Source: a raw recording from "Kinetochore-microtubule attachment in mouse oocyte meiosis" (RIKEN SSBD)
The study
The authors ask how the stability of kinetochore-microtubule attachments is regulated in space and time during meiosis I in mouse oocytes, including the role of Aurora B and C kinases.

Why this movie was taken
It is one of a set of recordings of oocytes expressing an H2B-tagged (chromatin-targeted) FRET sensor of Aurora B/C activity. The archive says 500 nM AZD1152, an Aurora kinase inhibitor, was added 1.5 h after nuclear envelope breakdown. The frame of addition and the stage at the first frame are not recorded, and the set may include untreated controls, so this oocyte's treatment is unsure. Left: confocal fluorescence, maximum projection of 5 planes 5 µm apart; green is the donor channel, magenta the acceptor, scaled separately, so hue is not a calibrated ratio. Right: transmitted light, middle plane. Field 30 µm, 0.119 µm per pixel; 47 frames about 5.03 min apart, 0 to 231.3 min. Ten frames are missing and black. Whole-field jumps are probably microscope re-centring. Images are smoothed, with fixed contrast; bleaching is uncorrected.

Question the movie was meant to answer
Does the sensor's donor and acceptor signal on the chromosomes change over time, and does it respond to AZD1152 if it was added?

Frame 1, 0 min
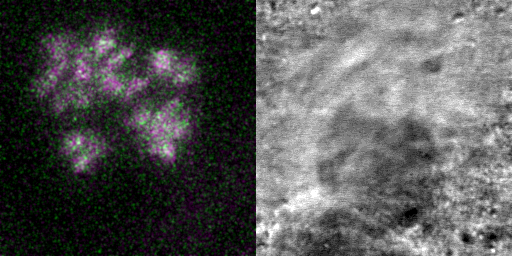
This is a mouse oocyte in meiosis I, when 20 bivalents, each a pair of homologous chromosomes held together by crossovers, must attach to a spindle built without centrioles. Kinetochores capture microtubules over hours, and many early attachments are wrong. In other work, Aurora B and C in the chromosomal passenger complex phosphorylate kinetochore proteins and loosen their grip on microtubules, allowing correction; attachments become stable later as phosphorylation at kinetochores falls. The H2B-tethered sensor reports the balance between these kinases and opposing phosphatases on chromatin, because phosphorylation alters energy transfer from donor to acceptor. If AZD1152 was added, kinase inhibition should shift that balance while phosphatases strip the sensor.

The chromosomes are now condensed but not aligned: they lie in several clumps with gaps between them, spread over nearly 20 µm, with no metaphase plate. They sit in cytoplasm poorer in granules than its surroundings, with no distinct nuclear envelope in this plane, so the oocyte is probably in early prometaphase, soon after envelope breakdown. Individual bivalents and kinetochores are not resolved, and the spindle is unlabelled. Donor and acceptor both mark the chromatin, so the sensor is loaded, but their speckled mixture is mostly noise and gives no reading of kinase activity yet.

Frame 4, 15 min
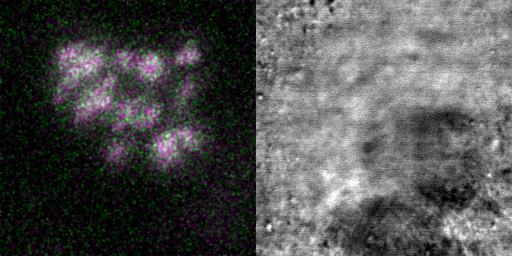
The chromosomes are being reshuffled rather than brought into a plate, as expected in early prometaphase. The clumps have changed partners and shape: the broad group on one side gathers by 10 min, then appears as a rounded cluster and an elongated one by 15 min, while smaller groups separate on the opposite side. The whole set still spans about 18 µm, so there is little net congression. Rearrangement by several micrometres within 5 to 10 min exceeds a shared drift of the field, though rotation or movement in depth could contribute, and single bivalents cannot be followed.

In other mouse oocytes at this stage, microtubules growing from many organising centres push chromosomes outward and slide them along the forming spindle, mostly through lateral contacts and chromosome arms. The same is probably happening here, before stable end-on attachment. Donor and acceptor remain together on all the chromatin, with no consistent shift between them, so there is no sign of altered Aurora B/C activity.

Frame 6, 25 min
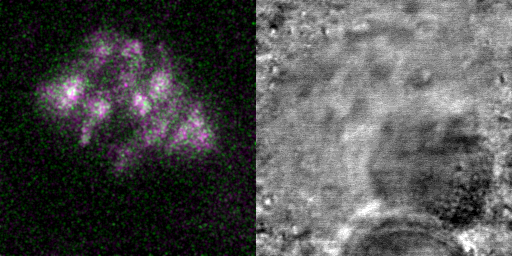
The bivalents are still being spread and regrouped rather than congressing. By 20 min the chromatin forms a loosely elongated group; by 25 min its broad clumps have loosened into smaller ones separated by chromatin-poor gaps, and the set spans about 20 µm. One compact, bright cluster sits at one end and a diffuse group at the other. Splitting fits individualisation of bivalents on the surface of a growing microtubule ball, which other work in mouse oocytes describes before chromosomes form a belt around the spindle (PMC12457643). An early belt is possible, but the projection could create the open pattern through rotation or overlap, and the spindle is unseen.

The chromatin as a whole is richer in acceptor relative to donor at 25 min: the background-subtracted ratio is about 6% above its level from 0 to 20 min, with acceptor slightly up and donor slightly down. In chromatin-targeted Aurora B sensors of the usual design, a higher acceptor-to-donor ratio reports less phosphorylation (PMC4798973). One frame cannot show that the shift will last, and neither its cause nor the time of any AZD1152 addition is known.

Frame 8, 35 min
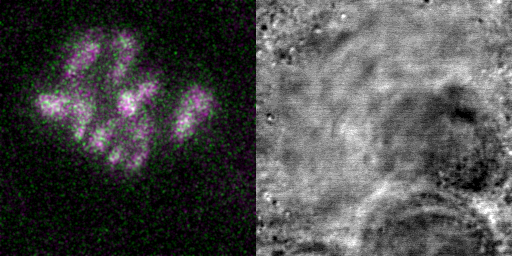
The bivalents are still spread out, but the chromatin now forms better-defined rods and short chains, with one group standing apart. Elongated clumps about 4 to 7 µm long replace much of the diffuse material, and a gap of 2 to 3 µm separates the outlying group from the rest. The whole set spans about 21 µm, so there is still no net congression. The rods are long enough to be single bivalents or a few overlapping ones. Their sharper outlines fit further individualisation, though better focus or a turn toward the imaging plane could contribute.

The outlying group was probably carried outward along microtubules, or left behind as its neighbours moved inward; the missing intermediate frame hides its route. The open arrangement remains compatible with chromosomes on the surface of a microtubule ball, but no ordered belt is evident.

Donor and acceptor still coincide on every clump, and the slight acceptor bias at 25 min has not grown into a clear shift, so there is no evidence of changed Aurora B/C activity.

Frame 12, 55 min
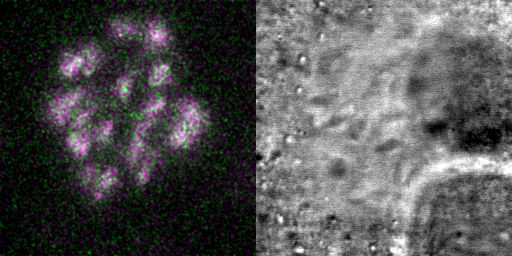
The bivalents are becoming better separated but are still not aligning. At 40 min the chromatin is still a connected mass plus the outlying group; by 55 min it has resolved into a dozen or more small clumps and short rods with clear gaps. The set is now rounder, roughly 19 by 22 µm. Dark rods in transmitted light coincide with several of these chromatin pieces, so some of the sharpening probably reflects a plane that now cuts through the chromosomes. Most elongated clumps at 40 and 55 min lean the same way, so bivalents already share a loose orientation.

Chromatin occupies the middle as well as the periphery, which suggests bivalents scattered over a microtubule ball and projected together, rather than an edge-on belt. Growing microtubules probably push the bivalents apart, which could expose more kinetochores to capture. The outlying group stays at the periphery. Two large round inclusions beside the chromosomes swing by roughly 20 to 35 degrees around them over these 15 min, so turning of the oocyte contents probably accounts for some of the apparent movement.

Donor and acceptor overlap on every clump, but their balance has shifted: the acceptor-to-donor ratio over all chromatin is now 5 to 6% above its level in the first 20 min. This is the direction expected from less phosphorylation, but expression or maturation of the two fluorophores could also cause it, and it cannot be tied to AZD1152.

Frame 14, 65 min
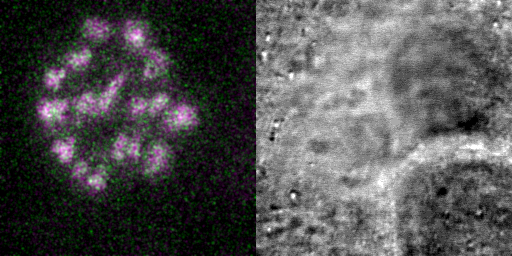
The bivalents are spacing out around the periphery, still without net congression. Most chromatin now sits in compact clumps along a broken ring, with a few groups inside it, and the whole set still measures about 19 by 21 µm. A ring is expected either from a prometaphase belt viewed down its axis or from chromosomes on the surface of a microtubule ball. The interior groups, including one rod, favour the ball or an incomplete belt, but the projection cannot decide.

The outlying group is no longer isolated. At 60 min a chain about 9 µm long links it to neighbours along the edge; by 65 min this has broken into separate clumps, and the group lies next to an inner pair. Rearrangement this fast fits bivalents sliding along microtubules on lateral, easily changed contacts, probably before stable end-on attachment, though rotation could contribute.

Donor and acceptor still coincide, and the raised acceptor-to-donor ratio has lasted: at 60 and 65 min it is 7 to 9% above the first 20 min. The sustained direction fits somewhat less Aurora B/C phosphorylation of chromatin, but sensor expression or maturation could also produce it, and a drug effect cannot be assigned.

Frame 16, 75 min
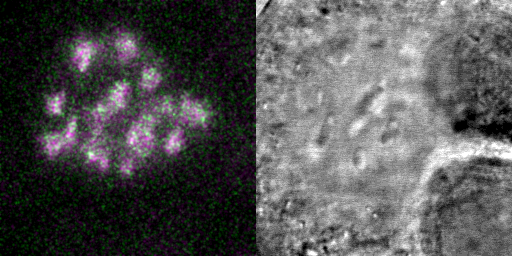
The bivalents are still being redistributed over the forming spindle, and the open ring of 65 min has not lasted. Chromatin has gathered toward one side, where clumps lie close together or overlap, leaving four well-separated groups on the other side. The set is somewhat flatter, about 21 by 18 µm, but this is not a plate, and tilt could produce it. Part of the change is collective: turning the 65 min pattern by about 12 to 15 degrees matches it better to 75 min, although much rearrangement remains. With the intermediate frame missing, individual routes are unknown.

An oblique chain of chromatin now crosses the interior, and its densest part matches a sharp rod about 5 µm long in transmitted light. Because that rod is in focus in the middle plane, some chromatin probably lies inside the set rather than only above or below it. This weakens the earlier idea that all bivalents sit on the surface of a microtubule ball. Several rods share a similar tilt, but the chromatin clumps were at least as well aligned at 40 to 65 min, so this is not a new step towards bi-orientation.

The acceptor-to-donor ratio dips to about 4% above its starting level at 75 min, a change close to the frame-to-frame scatter, so no fresh response is evident.

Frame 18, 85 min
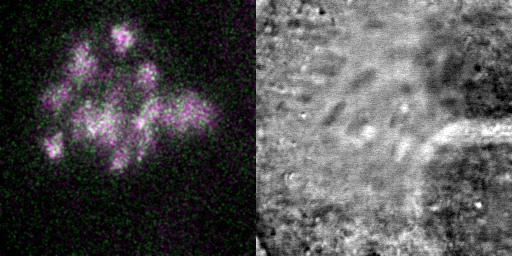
The bivalents are still being regrouped without net congression: the set again measures about 21 by 18 µm. By 80 min the interior chain seen at 75 min has merged into a crowded band on one side, and by 85 min this band has split into a broad central cluster and another at one end, joined by thin strands. Three groups opposite stay apart throughout, so rearrangement is uneven. Bivalents on lateral contacts probably slide and overlap within the band while the outliers have not been drawn in. A changed middle plane or rotation could account for some of the blurring.

Two or three dark rods about 3 to 4 µm long lie nearly parallel in transmitted light. They fit a shared axis, but not a newly emerging one: chromatin clumps leaned together more strongly at 40 to 65 min, and oblique parallel streaks were visible in transmitted light from 0 min. One rod has only faint chromatin signal at its position.

Donor and acceptor still coincide. Their ratio stays 5 to 8% above its level in the first 20 min without a further step, so no new response is evident.

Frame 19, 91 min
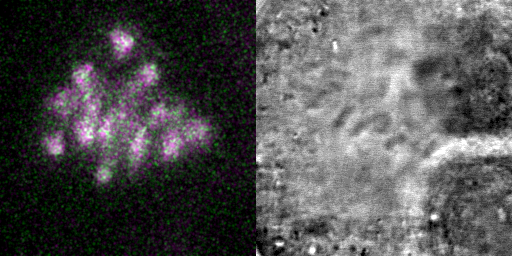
The bivalents are now separating again, still without forming a plate. The broad central cluster and the crowded end group of 85 min have both resolved into narrower clumps, and the set still spans about 20 by 18 µm. Four short, roughly parallel rods in transmitted light coincide with chromatin clumps and lie side by side in an oblique row about 10 µm long. Elongated chromatin clumps lean together strongly, as they did at 40 to 60 min, which supports a shared axis that has persisted or returned rather than one just appearing. Because the rods lie across the row, this could be part of a prometaphase belt, with bivalents lying along a spindle that is becoming bipolar, though the spindle is unseen.

Groups at the periphery remain well outside the row; one is joined to the interior by a diffuse strand, which could be a bivalent arm or overlap in projection.

Donor and acceptor keep the same raised ratio as at 85 min, so no AZD1152 response is evident in this interval.

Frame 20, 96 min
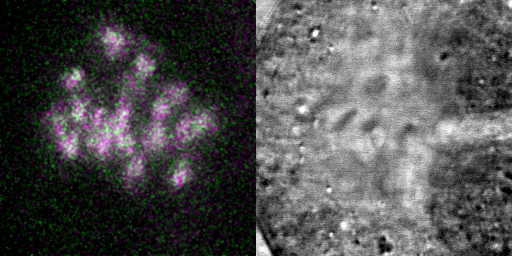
The bivalents are being regrouped unevenly again, with no net congression, but much of the change is a turn of the whole set. Rotating the 91 min pattern by about 16 degrees in the plane greatly improves its match to 96 min, and the round inclusions beside the chromosomes swing the same way, so the oocyte contents probably turned together. Beyond this, several central clumps have crowded into one broad, overlapping cluster, while two groups on the same flank stand clear of it. The set still measures about 20 by 19 µm. Gathering in the middle while groups remain outside fits bivalents sliding on lateral contacts that do not yet hold them at an equator.

Three dark rods with a similar tilt still coincide with chromatin and form a row about 7 µm long. The shared axis has therefore lasted 5 min, modestly supporting a partial belt, though fewer rods are in focus. The changed transmitted plane makes the route of individual rods uncertain.

A few peripheral clumps look slightly richer in donor, but this is not uniform, and the ratio over all chromatin stays within the scatter of the previous frames. There is no evidence of an AZD1152 response.

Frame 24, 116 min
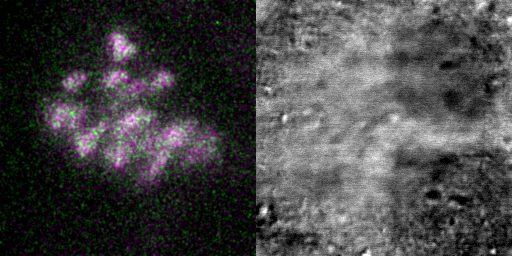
The bivalents are loosening from the central crowd again while keeping a common tilt, still without net congression: the set spans about 21 by 18 µm. At 101 min the central cluster belonged to a band crossing nearly the whole set, with a longer row of tilted dark rods along it. By 106 min the cluster had split, and by 116 min its chromatin lies in separate, elongated clumps. Most elongated clumps lean the same way, a strong alignment like that at 40 to 60 and 91 min after a looser moment at 101 min. This fits bivalents lying along a spindle axis, but the alignment comes and goes and is not a steady approach to bi-orientation. The rods in transmitted light are now faint, probably because the middle plane has shifted.

Four groups on one flank stay outside throughout. On the opposite flank, the isolated clump of 96 min is no longer separate by 101 min, and probably joined its neighbours. Partial gathering that soon reopens suggests that many attachments do not yet hold bivalents at an equator, though rotation could contribute.

The acceptor-to-donor ratio holds steady at about 6 to 7% above the first 20 min, with no new step.

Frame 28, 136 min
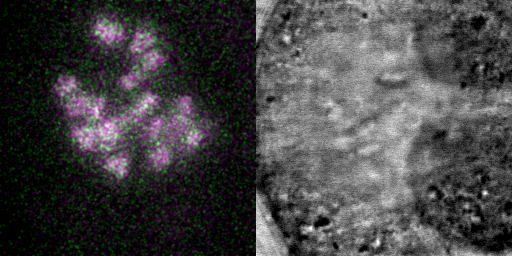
The bivalents are still changing their groupings without forming a plate; the set is slightly narrower and taller, about 19 by 19 µm against 21 by 18 µm. Until 126 min the outer groups largely kept their places. By 136 min several formed an oblique chain beside the outermost clump, another had joined the crowded flank, and a chromatin-poor gap had opened between. A turn of the whole set by about 12 degrees accounts for part of this, but the match stays imperfect after it. The remaining uneven movement fits attachments that hold some bivalents briefly and release them, though the intermediate frame is missing.

A central chromatin rod keeps the earlier tilt, supported by parallel rods in transmitted light at 121 and 126 min. The sharpest transmitted rod at 136 min matches a small clump lying at a different angle, so bivalent orientation is still only partly shared, as expected if many are not yet bi-oriented.

More than two hours into the recording, the acceptor-to-donor ratio remains about 6% above the first 20 min, with no step in this interval that would mark an AZD1152 response.

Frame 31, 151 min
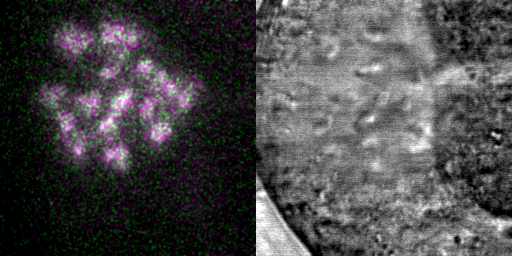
The chromosome set has turned more than it has spread, and congression has still not begun: the set spans about 19 by 18 µm, as at 136 min. Turning the whole 136 min pattern by 16 to 20 degrees in the plane reproduces much of the new arrangement, so many bivalents kept their neighbours while the set, perhaps with its spindle, rotated. Beyond the turn, the crowded flank of 136 min has opened into four or five separate clumps, while an oblique chain about 6 to 7 µm long runs along the opposite flank. Because 15 min pass between these frames, individual routes are unknown. The opening suggests that some bivalents are not yet held stably at an equator.

Two short chromatin rods in the centre lie nearly end to end with the earlier tilt, and transmitted light shows matching rods, so that axis persists locally. The flank chain leans the other way, keeping the shared orientation partial. In-focus rods from centre to flank support chromatin within the set's interior, against a purely surface arrangement.

Donor and acceptor coincide on every clump, with the ratio steady at the level reached by about 55 min, so no new response is evident.

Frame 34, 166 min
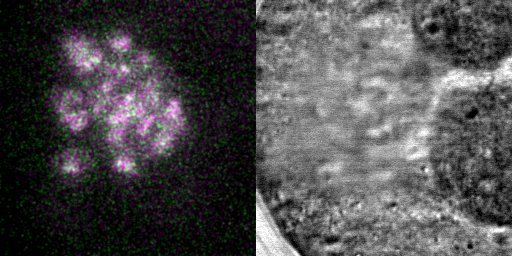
Some bivalents have moved closer together, giving the first narrowing of the set that lasts beyond one frame, though there is still no plate. The set spans about 19 µm across at 151 min, 18 µm at 156 min and 15 to 16 µm at 161 and 166 min, while its length stays near 17 to 18 µm. The set does not turn appreciably in the plane over these frames, so in-plane rotation does not explain the narrowing; this may be an early step of congression, but tilt in depth could foreshorten the set in the same way. The pattern also carries over from frame to frame better than in the first hour, so bivalents seem to change neighbours more slowly.

The gathering is uneven. Chromatin in the centre and along one flank merges into a broad overlapping cluster that absorbs the two end-to-end rods. Elongated clumps lose their common lean from 156 to 166 min, even though parallel streaks persist in transmitted light, so the shared axis is weaker here. On the opposite flank, the chain breaks by 161 min into a rounded group and a separate clump, which stays outside with several other groups. Many bivalents are therefore probably not yet held by stable, balanced attachments.

Donor and acceptor stay balanced within noise over this interval, so no new response is evident.

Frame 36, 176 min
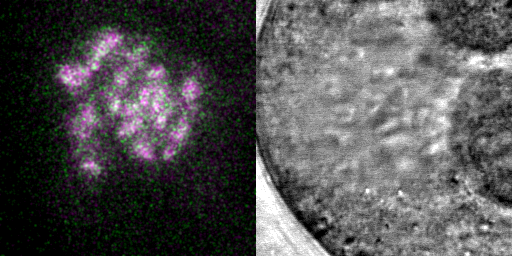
The apparent narrowing has partly reversed, so stable congression is still not established: the set widens from 15–16 µm to about 17 µm, while its length stays near 17–18 µm. The broad central cluster opens into separate clumps, and one clump on its far flank stands alone by 176 min. This weakens the earlier suggestion of early congression; the narrowing may have been rotation or brief gathering.

The outer groups on the opposite flank persist, and now form an arc separated from the central group by a chromatin-poor gap. One end clump, compact at 171 min, becomes a rod about 5 µm long by 176 min, reaching its neighbour. After allowing for the shared shift of the field, groups on opposite flanks seem to move in opposite directions, so the whole set probably also turned, perhaps with an unseen spindle. Tilted rods in transmitted light match central chromatin, so bivalents there probably keep their common orientation.

Donor and acceptor remain balanced within noise, with no evident AZD1152 response.

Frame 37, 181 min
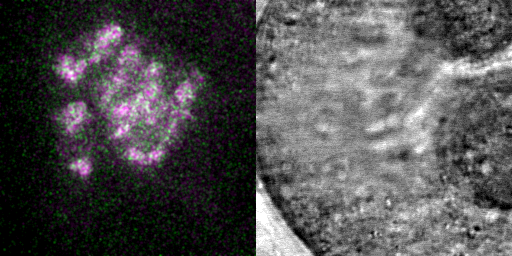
The bivalents are still regrouping without forming a plate, and the set holds its size, about 17 by 18 µm. This supports reading the earlier narrowing as temporary. Central clumps have merged into an oblique band, while two clumps at one end now form a short chain about 4 µm long beneath a chromatin-poor hollow.

The outer arc persists. Two of its groups have become more compact and lie about 1 µm farther out, widening the gap to the central chromatin, whereas the rod-shaped end group and its neighbour hardly move. That unevenness argues against field drift alone, although rotation could contribute. These outer bivalents are probably not yet under balanced tension from both poles that would centre them.

Parallel rods in transmitted light still match part of the central band, so the local shared axis continues. Donor and acceptor show no uniform shift, so no AZD1152 response is evident.

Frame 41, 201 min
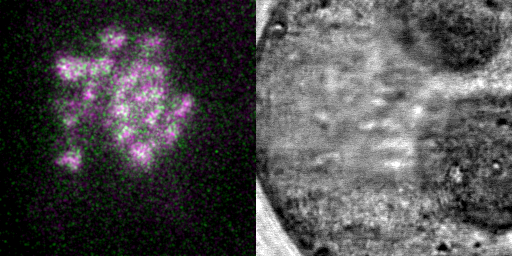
The bivalents are regrouping more through separation than congression, and no plate has formed by 201 min. The set measures about 16–17 by 17 µm, a reduction too small to distinguish from earlier fluctuations. One rounded group in the outer arc elongates and splits into two clumps by 196 min; these are fainter at 201 min, when weak chromatin bridges them toward the inner set. The rod-shaped end group also breaks up, leaving a separate clump while chromatin joins its neighbour. These look like bivalents separating, not homologues dividing, but single bivalents are unresolved.

The isolated clump on the far flank stands clear through 196 min, then rejoins a chain. Parallel streaks in transmitted light now form a row about 8 µm long along the central and end chromatin, supporting a partial belt of similarly oriented bivalents. The outer arc lies off this row, so those bivalents probably remain poorly centred.

Donor and acceptor show no uniform shift, so no AZD1152 response is evident.

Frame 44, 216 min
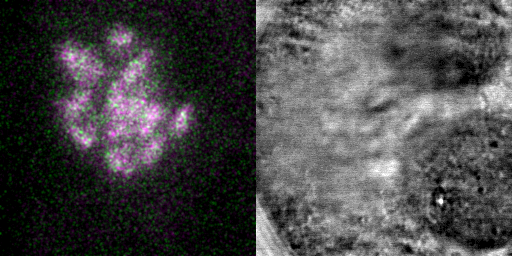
The bivalents are still changing neighbours without congressing: the set keeps its width of about 16 µm and is 17–18 µm long. The outer arc rearranges most after 211 min. Its isolated end clump moves about 2 µm toward the middle group, making a curved band, while the row at the other end becomes oblique and more compact. The chromatin-poor cleft beside the centre remains, so these groups come together along the periphery without being centred. On the far flank, one clump loses its link to the central mass and stands alone by 216 min. A turn of about 8 degrees between 211 and 216 min explains part of this, but the unequal movements fit bivalents without stable, balanced attachment.

The row of parallel streaks has faded, leaving one sharp, more oblique rod over central chromatin. The partial belt is therefore less secure, although the middle plane has shifted.

The missing plate alone does not show disrupted Aurora activity: alignment takes hours in other mouse oocytes, and a belt or plate viewed face-on could also look broad. The acceptor-to-donor ratio stays steady, about 7% above the first 20 min, with no new step.

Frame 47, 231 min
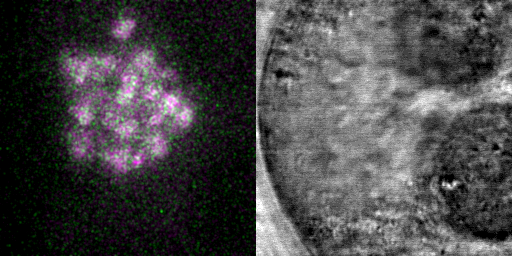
The bivalents are individualising again, and the recording ends without a recognisable plate or homologue separation. The central mass starts to open by 221 min, and by 231 min it has resolved into several small clumps. Chromatin now bridges parts of the cleft beside the outer arc. On the far flank, the clump that stood alone at 216 min comes close to its neighbours by 221 min and then joins a short oblique chain. The outermost end clump instead shifts about 1 µm away from the set, which measures about 16 by 18 to 19 µm with that clump included. These unequal movements suggest that attachments still do not hold all bivalents at an equator, though movement in depth could contribute.

Donor and acceptor overlap on every clump, and their ratio ends about 7% above the first 20 min, as it has been since about 55 min. Both channels are also brighter than at the start, so bleaching does not dominate; continued expression or maturation of the sensor could have shifted the balance. The rise is in the direction of less Aurora B/C phosphorylation, but this recording alone cannot separate kinase activity from sensor effects.

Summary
In meiosis I, kinetochores of paired homologues repeatedly capture and release microtubules. In other work, Aurora B/C loosens attachments until opposing phosphatases let them stabilise. Here the sensor marked chromatin, but the spindle and kinetochores were unlabelled.

From 0 to 25 min the condensed bivalents shifted within unaligned clumps about 20 µm across. From 35 to 65 min they individualised into rods and small clumps, ending in a broken ring, probably carried by mostly lateral contacts. In-focus rods inside the set at 75 min weakened the idea of a purely surface arrangement. Elongated clumps shared a tilt from the first frames, on and off, and lost it from 156 to 166 min. Crowding and reopening continued, but some apparent regrouping was the whole set turning by 12 to 20 degrees, notably at 91–96, 136–151 and 166–171 min. From 151 min the pattern carried over better between frames. Narrowing at 161–166 min partly reversed by 176 min. The set ended at about 16 by 18–19 µm, so it compacted modestly, although tilt could contribute. An arc of outer groups persisted late, and no recognisable plate or homologue separation appeared by 231 min.

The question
The movie answers partly. Donor and acceptor stayed together on chromatin, but their balance changed: the displayed acceptor-to-donor ratio, background-subtracted, rose 6–7% between 20 and about 55 min and then stayed there. In chromatin-targeted Aurora B sensors a higher ratio reports less phosphorylation (PMC4798973), so a modest fall in Aurora B/C activity is possible. Both channels brightened by about 30–40%, so bleaching does not dominate, but expression or unequal fluorophore maturation could shift the ratio. No abrupt step marks a drug addition. The same measure fell by roughly 7–10% around chromosome separation in three other oocytes of the set, so it can detect changes this small, although their drug status is also unknown. Drug efficacy cannot be judged: treatment and addition time are unknown and the oocyte may be a control. Chromatin-wide signal could miss local kinetochore changes. Calibrated ratios beside known controls are needed.

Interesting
1. Outer groups stayed uncentred and no separation occurred by 231 min, whereas the three other oocytes separated their chromosomes without a clear plate from about 160 to 215 min, two with a visible cortical bulge. This oocyte may have kept its checkpoint arrest, as in an untreated or less affected cell, or simply been slower. Confidence is high for the difference, low for its cause. Track kinetochores in 3D with labelled microtubules, with and without AZD1152.

2. Elongated chromatin clumps leaned together in this oocyte from the start, most strongly at 40–60, 91 and 116 min, with no direction common to the other movies. A shared axis could therefore precede any plate. Confidence is moderate for the tilt, low for bi-orientation. Image spindle poles and measure inter-kinetochore stretch.

3. The oocyte edge is first visible at 75 min, and the nearest chromatin stays about 6 to 9 µm from it until 231 min, while the centre of the set goes from about 17 to 14–15 µm. The set may approach the cortex slightly, or its centre may move as it compacts and turns. The edge's earlier absence shows little, because only 4 to 5 µm of field lay beside the chromatin. Confidence is low. Image the whole oocyte with labelled actin and spindle, then perturb actin.

